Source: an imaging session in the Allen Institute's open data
# The cells that answer when the picture is gone

In the upper layers of this mouse's primary visual cortex, the blank screen between patterns was about as eventful as the patterns themselves. The recorded excitatory neurons produced 9,245 large calcium transients during 1,500 one-second gratings, and 9,377 in an equal amount of the grey screen between them. What changed was which cells were active. About one active cell in seven was suppressed by gratings and did most of its firing in the gaps.

Many of these cells did more than resume their idling. In two-thirds of them, the strength of the return depended on the grating that had just held the cell down, and different cells favoured different gratings. For the next second they carried a record of a stimulus that was no longer there.

## The circuit and the experiment

Layer 2/3 of primary visual cortex receives signals from layer 4 and the thalamus and passes them to other cortical areas. Its excitatory neurons are selective, exciting one another in small networks under strong inhibition from local interneurons. Here neurons of the Cux2 class, which covers the upper-layer excitatory cells, made the calcium indicator GCaMP6f.

The mouse, a 103-day-old female, was held by the head, had no task and was free to run on a disc. She ran 69% of the time, typically at 49 cm/s. A two-photon microscope followed four sites, each 400 µm wide, at depths of about 140 and 250 µm. Of 648 cell bodies, 452 showed clear activity, and they are the cells described below.

For ten minutes, small grating patches appeared at 81 screen positions. Then, for 56 minutes, large drifting gratings appeared for 1 s each, separated by 1.25 s of grey. There were 100 kinds, combining four directions, five stripe widths (0.02 to 0.32 cycles per degree) and five drift rates (1 to 15 cycles per second). A final minute had no stimulus.

The standard results held. Gratings were told apart by 82% of the cells, and 40% had a measurable receptive field. Two hundred cells (44%), called driven cells here, increased their activity on average and reached half their response within 0.15 s. Some of that light comes from the neuropil, the mesh of fibres around each cell, and 126 remained driven with its signal removed in full.

Activity is given in two ways. The calcium signal is expressed in units of each cell's own standard deviation (SD). A large transient is an abrupt rise of more than five times the noise, probably a burst of spikes.

## 1. Gratings move activity from one set of cells to another

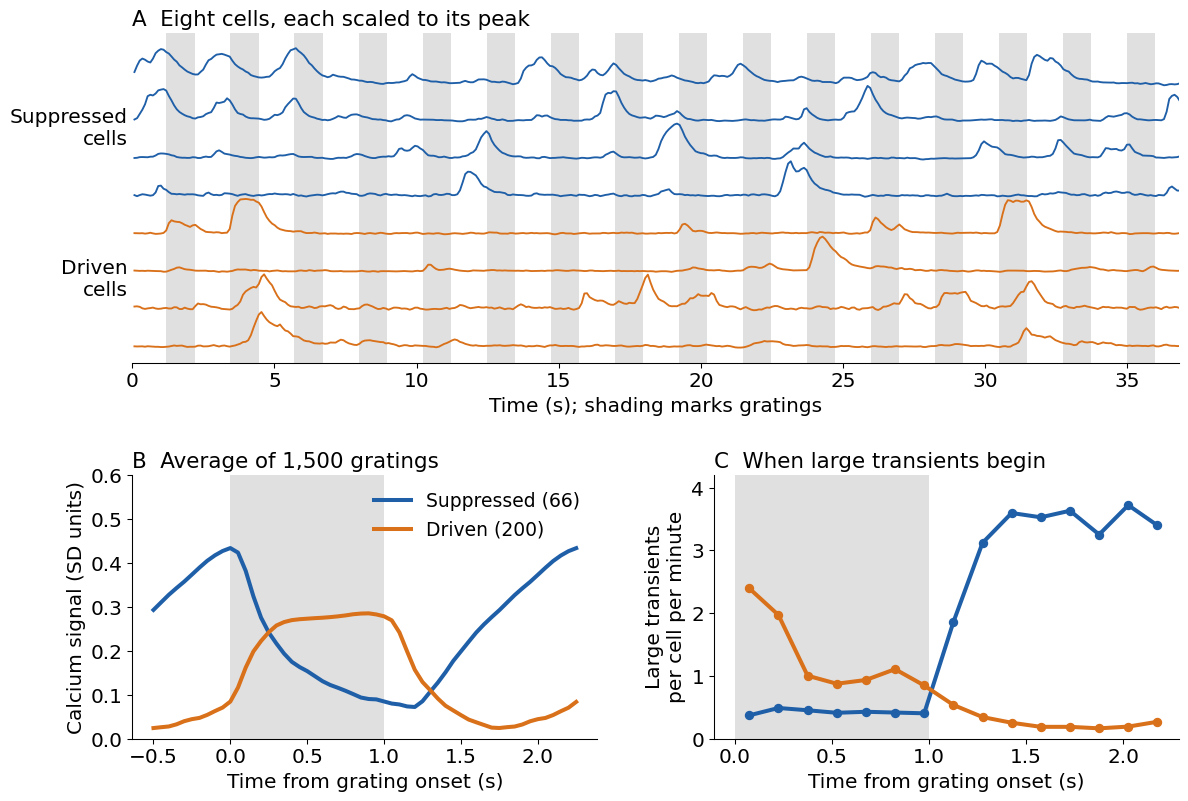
Sixty-six cells (15%) dimmed when a grating appeared, completing half of their fall in about 0.23 s. As a group they dimmed for every one of the 100 gratings, and the typical cell did so for 82. They made 709 large transients during gratings and 5,734 in the last second of grey, an eightfold difference. One cell made 446 in the grey and a single one during gratings. Driven cells did the reverse, with 6,676 during gratings and 1,111 in the grey.

The suppressed minority therefore supplied 61% of all large transients on the blank screen. Just ten cells supplied a third, while the typical suppressed cell made one in only about 3% of gaps. The dimming belonged to the cell bodies. It exceeded any dimming of the neuropil, and 55 of the 66 cells individually made significantly more large transients in the grey.

Suppressed cells were equally common at the two depths (15% and 14%) but uneven across sites (6% to 25%). The 25 most reliably suppressed cells leaned towards the shallow level, although nine of them came from a single field.

Their average signal climbs through the grey as if anticipating the next grating (panel B). The transients suggest something simpler (panel C). Their rate stepped from 0.4 to about 3.5 per cell per minute within 0.4 s of the grating's end, then stayed level. The climb probably reflects calcium building up, together with differences between cells, which took a reproducible 0.3 to 1.0 s to get halfway back.

Other work offers a likely mechanism. High-contrast gratings recruit inhibitory somatostatin cells and suppress the VIP interneurons that restrain them, and layer 2/3 excitatory cells as a population respond better to low contrast than to high (Millman et al., 2020, eLife). A strong grating may thus impose broad inhibition that only well-matched cells overcome. That study puts the classical share of cells suppressed by all gratings at 1–5%. The 15% here is a more lenient count, and the most reliable 25 cells amount to 6%.

## 2. Suppressed cells report the grating after it ends

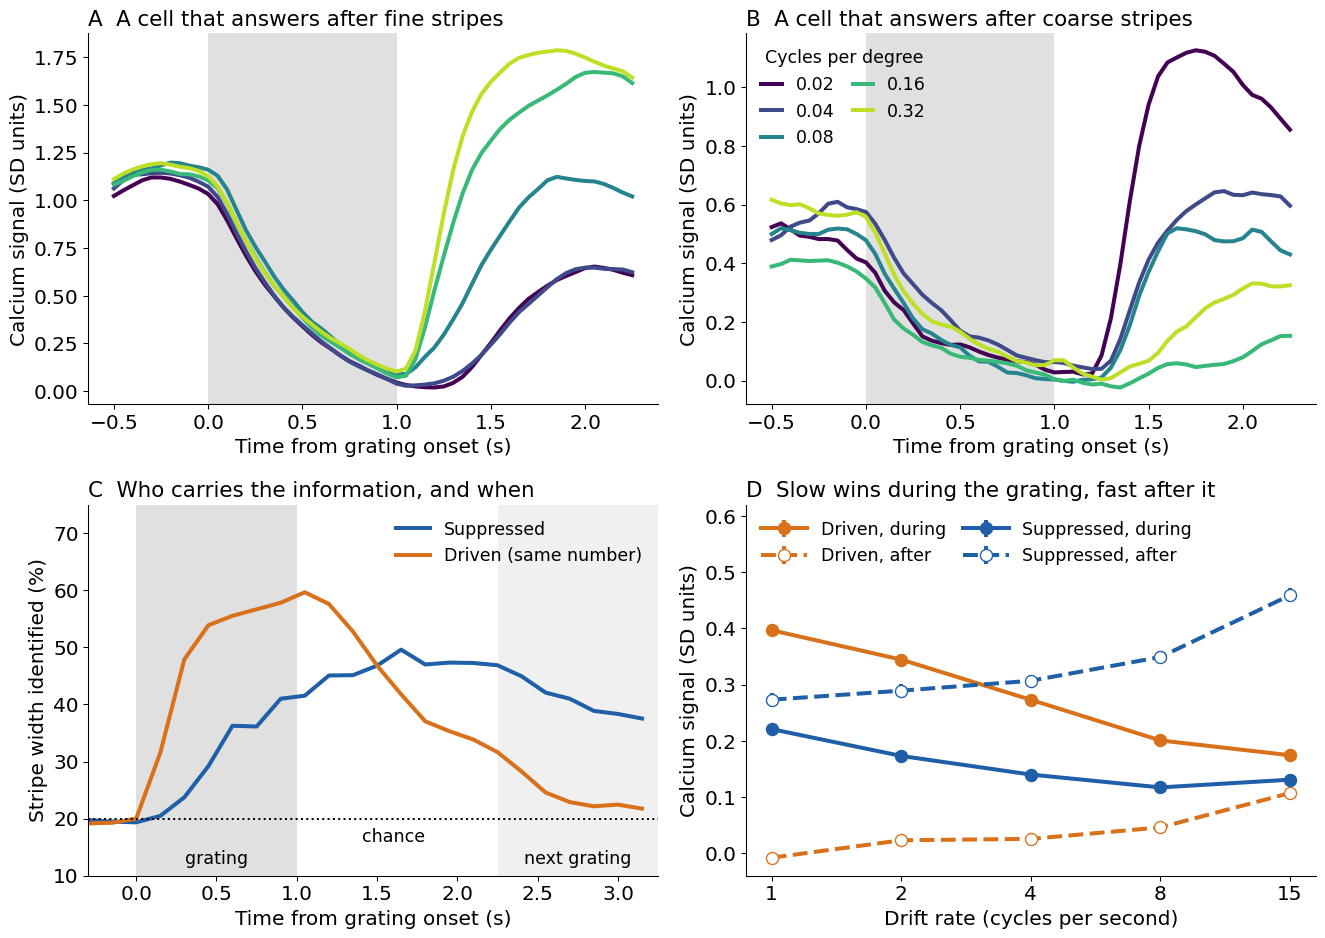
The two cells in panels A and B fell nearly silent whatever the stripe width. Once the screen was blank, one surged after fine stripes and the other after coarse stripes. In 45 of the 66 suppressed cells, activity in the grey depended on the preceding grating. Among the 41 sensitive to stripe width, 20 preferred the finest and 10 the coarsest, and 34 kept the same preference in separate halves of the trials. A single shared recovery signal could not produce such opposite preferences.

Activity of the suppressed cells in the grey identified which of five stripe widths had been shown on 53% of held-out trials, where chance is 20%. That was better than they managed while the grating was visible (45%). An equal number of driven cells scored 69% during the grating and 43% afterwards. Panel C follows the scores in 0.3 s snapshots. Just before the next grating, suppressed cells led by 47% to 32%, or by 31% to 21% counting only newly arising activity.

The suppressed cells' return was a new pattern of activity, and indicator lingering from the grating cannot account for it. The pattern that distinguished stripe widths during the grating was almost useless afterwards (23%). Pupil, gaze and running did carry some information about stripe width (32%), but the cells still scored 50% with those influences and their own earlier activity discounted. Removing the neuropil signal in full left the score at 53%.

The division of labour was incomplete. Forty-two suppressed cells also showed some selectivity during the grating, and the group identified direction no better afterwards (40%) than during it (45%; chance 25%). All 200 driven cells together still identified stripe width in the grey on 58% of trials, though largely through leftover calcium.

Both overshoot and lingering suppression seem to contribute. During running, the 45 selective cells reached 0.91 SD after their favoured gratings and only 0.18 SD after their least favoured. Their level on a prolonged blank screen lay between, at 0.59 SD, though that estimate rests on just 34 s.

Mouse visual cortex is known to produce a late, orientation-selective response for about two seconds after a flashed grating, but that response was not evident after flashes longer than 0.2 s (Funayama et al., 2015, PLoS Biology). Under anaesthesia, its cells can also rebound after artificially imposed inhibition (Shapiro et al., 2025, Journal of Physiology). My guess is that the suppressed cells receive selective input throughout the grating, hidden because calcium cannot show how far below threshold a neuron sits. When the grating ends, the adaptation or rebound left by that input becomes visible. Nothing here shows that the mouse uses this trace as a memory.

## 3. Slow gratings drive the circuit, and fast ones leave the larger aftermath

Drift rate had opposite effects during and after a grating, and both groups followed the same pattern (panel D above). Of 193 selective driven cells, 92 preferred the slowest drift and only 16 the fastest. Their average signal fell from 0.40 SD at 1 cycle per second to 0.17 SD at 15. A few suppressed cells also broke through during slow gratings, giving that group three times as many large transients at the slowest drift as at the fastest.

In the following grey the order reversed. The suppressed cells' signal rose from 0.27 to 0.46 SD over the same range. Of the 40 that were sensitive to drift rate, 30 returned most strongly after the fastest gratings.

This aftermath was not theirs alone. The neuropil shared it and explains most of the parallel rise in driven cells. With that signal fully removed, it held in 14 of the 21 suppressed cells that remained sensitive. Large transients were only about a tenth more frequent after the fastest gratings than after the slowest in suppressed cells, but 40% more frequent in the much quieter rest of the population.

Fast gratings may release the whole network sooner because they drive it weakly and leave less inhibition behind. Another guess places the cause in the eye. A slow grating could leave a brief afterimage that keeps acting as contrast, whereas a fast one would average to grey.

## 4. Half of the most suppressed cells are quieted from their own part of the visual field

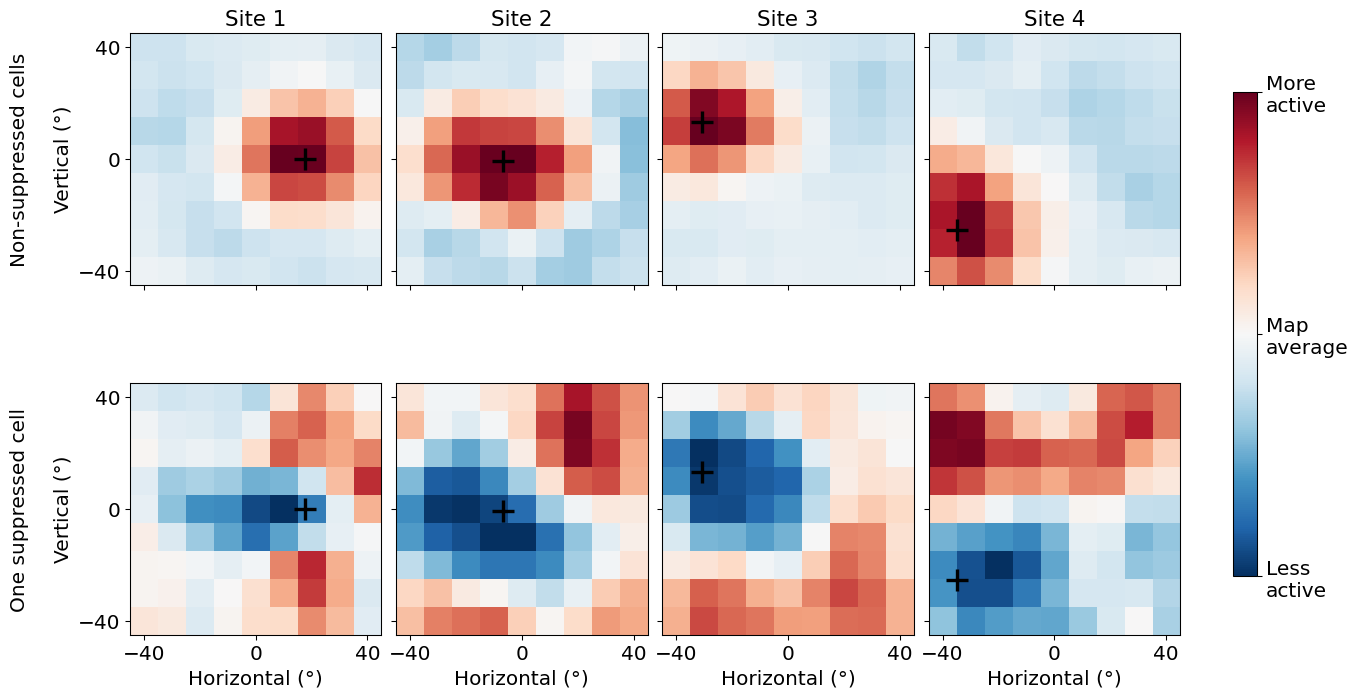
A large grating could silence a cell simply by covering its inhibitory surround. Such a cell should be excited by a small, well-placed patch. Few of the most reliably suppressed cells behaved that way.

Each site responded to its own region of the screen, marked by a cross, and these regions lay up to about 60° apart. Patches near that spot, compared with distant ones, excited 100 of the 200 driven cells (a third, judging by large transients alone) and lowered activity in one. They excited at most one of the 25 most reliably suppressed cells and lowered activity in 12, six of which showed the effect even before neuropil correction. The lower row shows a hand-picked example from each site, with a hole near the neighbours' peak.

The wider suppressed group was more mixed, with 16 of 66 cells lowered and nine excited, so ordinary surround suppression may explain some of the weaker cases. For the locally quieted cells, plausible causes are inhibition recruited by their immediate neighbours, or the loss of an input that itself prefers a blank region. They may signal that one particular part of the scene is empty. The red flanks in their maps are relative to the map's average and do not establish that distant patches excite them.

## 5. Running strengthens both groups, and the gratings pace the running

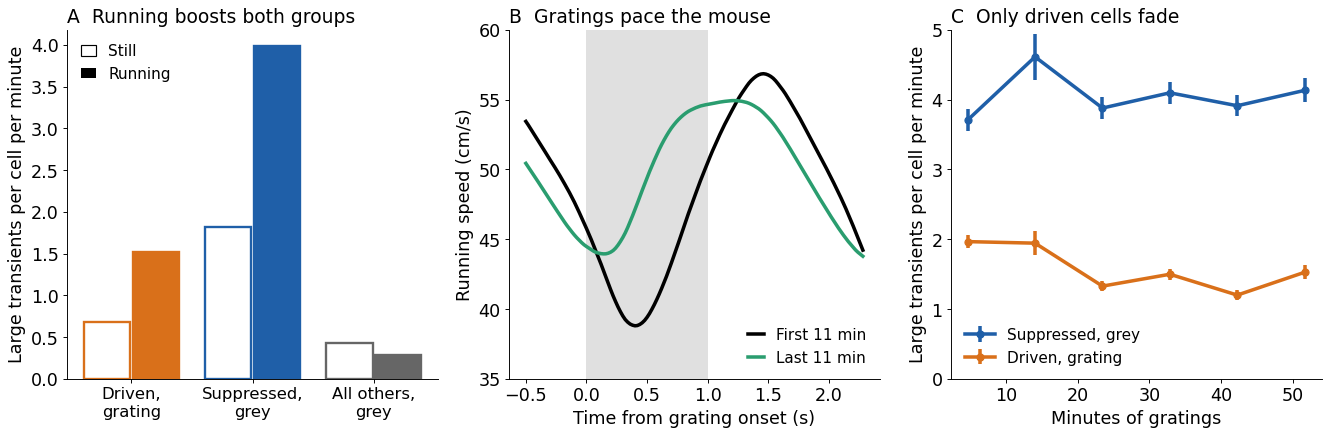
Running, with the arousal that accompanies it, roughly doubled the activity of each group in its own half of the cycle (panel A). Driven cells went from 0.68 to 1.52 large transients per minute of grating. Suppressed cells went from 1.82 to 3.98 per minute of grey. The pooled grey-screen rate of all other cells fell from 0.43 to 0.28, although about as many of them rose as fell. The suppressed cells' share of blank-screen transients therefore rose from 42% at rest to 71% during running. They were not unanimous: five cells supplied about 60% of the gain, and running significantly raised the grey-screen signal in 28 and lowered it in 11.

The balance between picture and blank also shifted. At rest, the whole population made more large transients in the grey than during gratings (0.63 against 0.40 per cell per minute). During running, gratings were slightly ahead (0.92 against 0.82). The near tie over the session partly reflects how much this mouse ran.

Running is known to raise the activity of several interneuron classes along with visual responses (Pakan et al., 2016, eLife). My guess is that added excitation together with added inhibition favours whichever cells are already near threshold.

Unexpectedly, the mouse ran in time with the screen, although nothing rewarded her for it (panel B). She had already been surging every two to three seconds before the large gratings began, so they may have captured an existing habit. Her speed swung from 43 cm/s just after a grating began to 56 cm/s just after it ended, and rose in this way on 83% of running trials. Over the hour the swing shrank from 18 to 11 cm/s, and its low point moved from 0.40 to 0.14 s after grating onset. The driven cells' response time stayed constant. The shift probably reflects a fading hesitation at each onset: early on, medium stripes slowed her by about 10 cm/s and the finest hardly at all.

This raises the possibility that suppressed cells merely signal slowing down. They do not: when the mouse stood still, 64 of the 66 still dimmed during gratings, and they still identified the previous stripe width on 39% of trials.

## 6. Driven cells fade early, and suppressed cells persist

Between the first and last thirds of the gratings, with the mouse running in both, driven cells lost 31% of their large transients, from 1.96 to 1.35 per minute (panel C above). The fall was essentially complete within 25 minutes, before the pupil narrowed late in the session. Their calcium response shrank in 159 of 200 cells. Suppressed cells held steady at 3.9 and 4.0 per minute.

Habituation of visual drive is the probable explanation, although loss of focus may add to it. In the two fields that drifted only 1.5 µm, the calcium response still shrank by a quarter, but large transients fell by 16%, against 32% elsewhere. The very start of the block tilted the balance furthest towards driven cells. Over the first 15 gratings, a small sample, they made 2.9 transients per minute, about as many as suppressed cells made in the grey.

When the gratings stopped for good, the suppressed cells carried on. During running in the final blank minute their signal averaged 0.49 SD, close to the 0.46 SD they had been reaching at the end of each gap. They need no rhythm to be active.

Activity that builds between images is well known in VIP interneurons and was rare in excitatory cells during a familiar-image task (Garrett et al., 2020, eLife). In other visual and parietal areas, such ramps occur even with unpredictable timing and appear to be recovery from the last stimulus (Huang et al., 2026, Science Advances). These cells fit that reading, although a fixed interval cannot exclude some anticipation.

## 7. The suppressed cells are not one assembly

Although they share a schedule, suppressed cells mostly fluctuated independently. With stimulus and behaviour accounted for, pairs at the same site had a trial-to-trial correlation of only 0.03 in the grey, and pairs at different sites 0.02. What structure there was followed preference. Within a site, suppressed cells that favoured similar gratings correlated at 0.07, against 0.01 for dissimilar ones. Driven cells followed the same rule during gratings, at 0.08 against 0.02. Such weak, preference-based coupling would fit several small networks, each with its own inputs.

From trial to trial, the two groups did not behave as a seesaw either. When driven cells responded unusually strongly to a given grating, suppressed cells were slightly more active afterwards (correlation about 0.2). But their activity had been equally raised before that grating appeared, and the link fell to about 0.05 with the neuropil signal fully removed. It probably reflects a slow fluctuation shared across the tissue, and is no evidence for a rebound. Across the 100 kinds of grating, those that excited the driven cells most left a somewhat weaker return (correlation −0.3).

## What this session adds

In this one mouse, layer 2/3 contained a small set of cells, a few of them very active, that marked the absence of strong contrast, was strengthened by running, and described the preceding grating for more than a second. An account limited to responses during the stimulus would have missed about half of the circuit's large transients.

Inhibition itself was not recorded, and the cells' excitatory identity rests on their genetic label. Only one high contrast was shown, so some suppressed cells may really prefer faint patterns. Voltage recordings, with varied contrasts and gap lengths, would show whether their selective return is built from hidden inhibition or inherited from earlier in the visual pathway.

